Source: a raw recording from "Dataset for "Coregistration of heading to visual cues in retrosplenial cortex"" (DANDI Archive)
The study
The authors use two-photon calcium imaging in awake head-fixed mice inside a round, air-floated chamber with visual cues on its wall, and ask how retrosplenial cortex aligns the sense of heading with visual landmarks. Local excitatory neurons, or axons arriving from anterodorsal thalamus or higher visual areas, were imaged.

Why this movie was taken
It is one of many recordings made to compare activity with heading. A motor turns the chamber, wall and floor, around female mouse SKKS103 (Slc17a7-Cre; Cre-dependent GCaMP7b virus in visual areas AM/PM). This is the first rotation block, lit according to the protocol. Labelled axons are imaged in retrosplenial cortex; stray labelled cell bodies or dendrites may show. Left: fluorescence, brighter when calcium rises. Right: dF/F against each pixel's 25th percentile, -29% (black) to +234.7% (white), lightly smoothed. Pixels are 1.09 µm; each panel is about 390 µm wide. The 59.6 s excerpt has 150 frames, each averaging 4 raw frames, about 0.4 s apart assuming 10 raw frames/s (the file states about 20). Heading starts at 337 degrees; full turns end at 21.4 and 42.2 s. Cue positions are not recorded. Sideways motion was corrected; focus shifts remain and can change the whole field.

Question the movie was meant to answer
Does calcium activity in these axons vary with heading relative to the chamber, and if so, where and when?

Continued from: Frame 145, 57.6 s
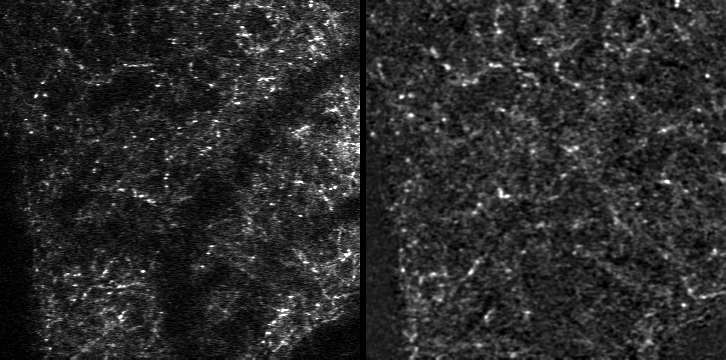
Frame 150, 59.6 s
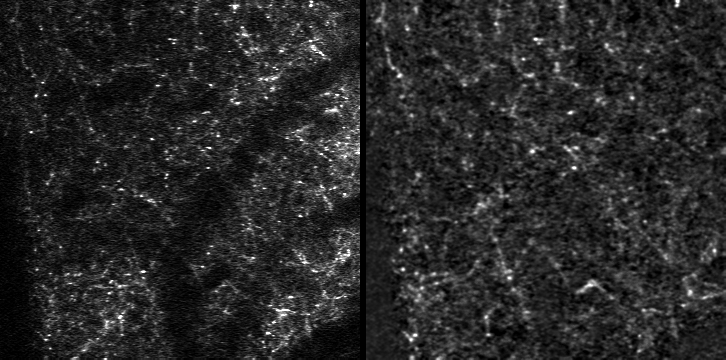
Several axons probably change activity as the excerpt ends, though slow depth drift may contribute. The bent mid-field bouton cluster is still clear at 58.0 s and keeps weakening without a new jolt, as expected when firing has stopped and calcium is cleared. The kinked line by the upper vessel shadow fades more gradually, remaining clear at 58.8 s and fainter by 59.6 s.

Meanwhile a beaded thread near the lower vessel shadow and a small bent process beyond it emerge by 58.4 s and hold in place, so calcium may be raised in both. A fibre along the edge opposite the dense labelling strengthens, and the small bouton group that peaked at 13.6 s becomes faintly visible again. Recorded heading is 229 degrees at 58.5 s, past the 202 degrees of that earlier peak and short of the 268 degrees at which the long axon near this edge appeared, so neither is a close match.

Upright fibres at the upper edge appear too, while some earlier bright boutons dim, which fits refocusing. Across nearly three turns, the fibres that can be followed do not fire at a consistent heading: the shared three-fibre burst came near 255, 189 and 24 degrees. Depth drift and repeated movement leave weaker tuning in other axons possible.

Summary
Excitatory neurons in visual areas AM and PM send axons to retrosplenial cortex. Spikes open calcium channels at their boutons, triggering glutamate release, and GCaMP7b reports that calcium with a lag. Throughout, activity appears sparse: a few fibres stand out while most stay near baseline. The clearest activity is a burst shared by an upright axon, an oblique segment below it and a fibre near the upper edge, which brighten within one frame at 16.4, 34.0 and 45.6 s and fade over a few seconds, with neighbouring boutons sharp. A bouton group peaks at 13.6 s, fibres by the large vessel at 28.8–30.4 s and a bouton cluster at 56.4 s. Other signals are slow: a kinked axon beside the lower vessel is raised from about 8.8 s into the second turn and is near baseline by 35 s, a branching axon appears at 36.8 s and lasts about 10 s, and a long axon is raised from 38.4 to at least 52.8 s. The brain shifts often (3.2, 6.4, 12.4, 15.6, 17.6, 20.4, 25.6, 36.0–36.4, 38.0, 43.2, 46.4, 49.2, 53.6 and 55.6–56.8 s), usually recovering within about a second. The bouton pattern also drifts and changes lastingly at 36–38 s, just as the branching and long axons appear, so part of their signal is probably focus.

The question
The movie answers this only partly: calcium varies over time in individual axons, but the fibres that can be followed do not vary consistently with heading. The shared burst comes near 255, 189 and 24 degrees and fails to repeat when heading returns to 255 degrees at 37.6 s. The kinked axon stays raised through the start of the second turn and shows no new rise where it first brightened. The branching and long axons were dark at matching headings in the first turn, and the straight process of 0–7 s reappears at 15.6 s only when the tissue is displaced, so its loss is probably depth drift at least in part. Across the brighter spots, activity one full turn apart is no more alike than activity at other offsets, although strong tuning in a tenth of them should have shown. Weak or rare tuning, or tuning hidden by drift, remains possible. Fewer than three turns, without cue positions, cannot settle it.

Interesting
1. Three separate fibres burst together three times, 17.6 and 11.6 s apart, at unrelated headings. They may be branches of one axon or several axons with a shared drive such as arousal. I am confident of the events, unsure of the cause. Test: trace the fibres in a volume and record pupil, running and face together with heading.

2. Brain movements are frequent but scattered over headings. In another recording from this mouse they were commonest while the chamber was almost still and absent late in steady turning, so rotation itself is probably not the trigger. Since axial shifts of a few micrometres change bouton brightness (PMC7318612), tuning needs checking against displacement. Confidence is moderate. Test: a calcium-insensitive red label and video of stepping, over many turns, lit and dark.

3. Boutons within about 20 µm brighten together (13.6, 56.4 s) without a visible active parent axon. They may share one terminal branch, or calcium entry may be locally regulated: in corticostriatal axons, boutons on one branch can respond differently (PMC12488484). I am moderately sure of the grouping, unsure of the cause. Test: trace sparsely labelled axons and image their branches simultaneously.

